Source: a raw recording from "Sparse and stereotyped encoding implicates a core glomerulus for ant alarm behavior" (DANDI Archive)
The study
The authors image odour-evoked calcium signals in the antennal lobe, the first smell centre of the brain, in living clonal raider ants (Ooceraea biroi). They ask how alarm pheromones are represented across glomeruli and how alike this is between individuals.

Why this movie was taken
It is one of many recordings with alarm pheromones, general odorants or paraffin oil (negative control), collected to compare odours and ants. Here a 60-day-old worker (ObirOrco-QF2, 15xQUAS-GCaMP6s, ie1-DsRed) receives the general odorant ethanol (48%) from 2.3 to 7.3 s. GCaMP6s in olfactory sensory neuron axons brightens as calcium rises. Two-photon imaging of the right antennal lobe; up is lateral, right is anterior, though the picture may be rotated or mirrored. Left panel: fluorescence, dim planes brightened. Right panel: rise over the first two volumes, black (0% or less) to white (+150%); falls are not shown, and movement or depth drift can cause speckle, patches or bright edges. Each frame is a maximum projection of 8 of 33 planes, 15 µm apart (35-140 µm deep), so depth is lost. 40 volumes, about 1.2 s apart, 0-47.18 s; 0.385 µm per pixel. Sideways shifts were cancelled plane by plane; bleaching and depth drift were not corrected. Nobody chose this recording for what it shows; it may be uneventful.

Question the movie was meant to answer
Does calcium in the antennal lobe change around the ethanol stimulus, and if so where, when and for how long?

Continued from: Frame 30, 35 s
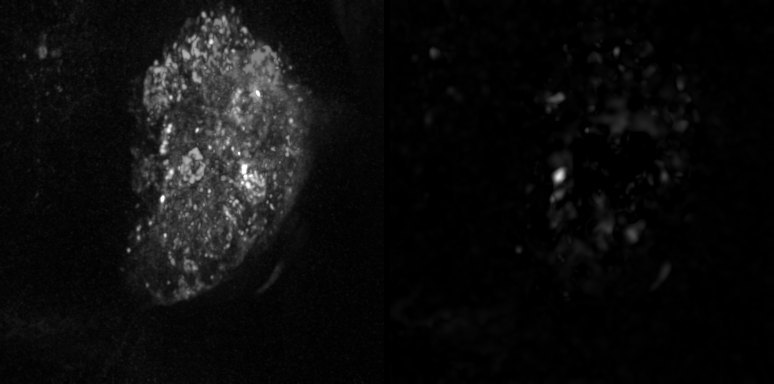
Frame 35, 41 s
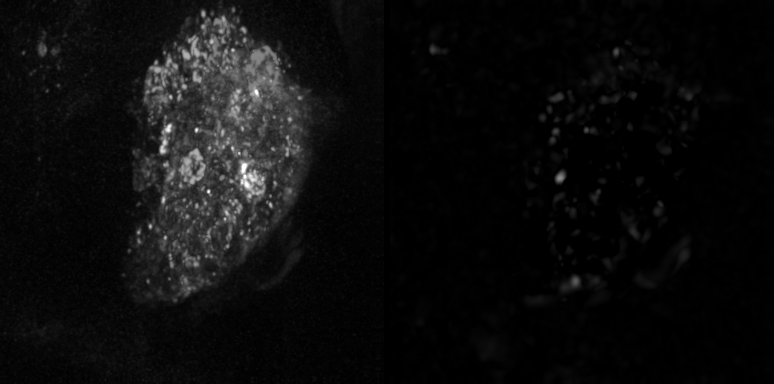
The sensory axons in the medial half flare and fade too fast for calcium signals, about twenty-nine to thirty-four seconds after ethanol ended, so the lobe is probably still shifting there. A haze with bright specks appears at the medial tip at 36 s, shrinks, gives way to a broader haze farther laterally at 39 s, returns to the tip at 40 s and has mostly gone by 41 s, while the strip outside the lobe changes shape. The lateral clumps stay low, so my 35 s view that the swings had subsided holds only for the lateral end.

The anterior-medial patch, which I allowed might be firing, brightens and elongates at 39 s, then almost vanishes in one volume; displacement now explains it better.

The posterior-margin spot keeps its place through all this, shrinking and dimming slowly as its medial neighbour disappears. Waning spontaneous firing fits, but so does gradual settling of an axon tuft, or bleaching.

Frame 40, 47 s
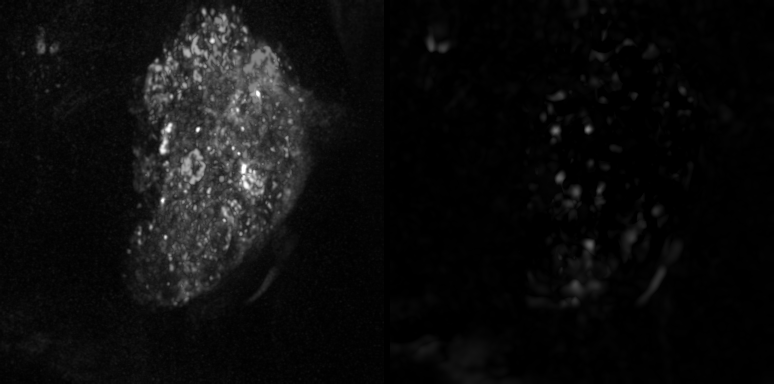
The posterior-margin sensory axons lose most of their remaining apparent calcium rise about thirty-five to forty seconds after ethanol ended. Their spot holds a reduced level from 42 to 45 s, roughly a third of its peak rise, drops sharply at 46 s and partly recovers by 47 s. Waning spontaneous firing remains possible, but a drop and recovery within two volumes suggests movement. The terminals just medial to the spot also form a glomerulus-sized patch at 44 s, which spreads at 45 s, contracts at 46 s and breaks into beads by 47 s, so local displacement is at least as likely.

The lobe is still moving at its medial end: haze there spreads at 45 s, nearly disappears at 46 s and returns at 47 s, faster than GCaMP6s could readily follow. The strip outside the lobe alternates between a curve and straight lines in step with it. The lateral clumps stay low.

Nothing late in the recording resembles a return of odour input. The lateral-half ring's rise from about 5 s, with its peak near offset and gradual fade by about 16 s, remains the best candidate for an ethanol response and did not recur during the later swings. The posterior-edge and posterior-lateral rises are well timed too, but movement disturbs them more.

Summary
Olfactory sensory neurons carry odour signals from the antenna into the antennal lobe, where their axons end in glomeruli. GCaMP6s reports calcium in those terminals, so this is input to the lobe. The terminals were at rest at 0 s. During ethanol (2.3-7.3 s), a ring-shaped glomerulus in the lateral half began to brighten at about 5 s, peaked about 25% above its start near 8 s, and faded smoothly to its starting level by about 16 s. A patch on the posterior edge built up from 5 to 7 s, to about 70%, then broke up; a posterior-lateral spot spread into a partial ring, peaked near 8 s and faded by about 13 s.

Movement overlies this. Between about 12 and 29 s the lateral terminals repeatedly gained and lost large apparent rises, collapsing within one volume at 18, 24 and 29 s while axon outlines and tissue outside the lobe changed too, so the brain was probably moving in depth. A posterior-margin spot appeared at 23 s and waned slowly from about 35 s. At 47 s the medial end was still shifting.

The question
Calcium probably does change around ethanol, in a few glomeruli. The lateral-half ring is the strongest case: it rose from about 5 s, peaked about a second after offset and declined over the next seven or so. The tissue around it stayed within a few percent of its start to about 12 s, then dipped slightly, and the rise remains after allowing for how surrounding axons moved. In a second ethanol trial from the same ant, the same ring rose about 10% and faded by about 18 s, and the posterior-lateral region rose too, although the lobe also changed depth then. A paraffin-oil trial from this ant showed no such rise in the corresponding regions, but the lobe sat differently and the ring was not recognisable, so that control is imperfect. The posterior-edge patch is likely but less secure, because it fragmented as the tissue moved.

The widest rises (16-28 s) began about eight seconds after offset, and their one-volume collapses fit movement better than GCaMP6s decay. By 47 s the ring was about 20% dimmer than at the start, against about 9% for the lobe; bleaching or depth could explain this, and a fall in calcium cannot be excluded. Weak input could have been missed.

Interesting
The lateral-half ring brightens mainly along parts of its rim and less in its core. Sensory terminals may concentrate at the glomerular edge, with other neurites or fewer axons in the core. I am fairly confident that its calcium rose, and moderately confident of the structure. Co-labelling axons and synapses would test the structure; repeated ethanol and paraffin-oil trials, aligned in depth and with a calcium-insensitive reporter, would test the response.

The posterior-margin spot doubles in brightness at 23 s and persists through several swings before waning. It could be spontaneous firing in a few receptor neurons, or a displaced axon tuft. My confidence in firing is low. Odour-free recordings and silencing the antenna would help separate these.

The apparent swings return every few seconds, with collapses at 18, 24 and 29 s. Muscle, gut or haemolymph pumping could drive them. I am fairly confident of the movement, but not of its cause or rhythm, since 1.2 s sampling could miss faster cycles. Fast imaging of a structural marker with simultaneous body video would test this.

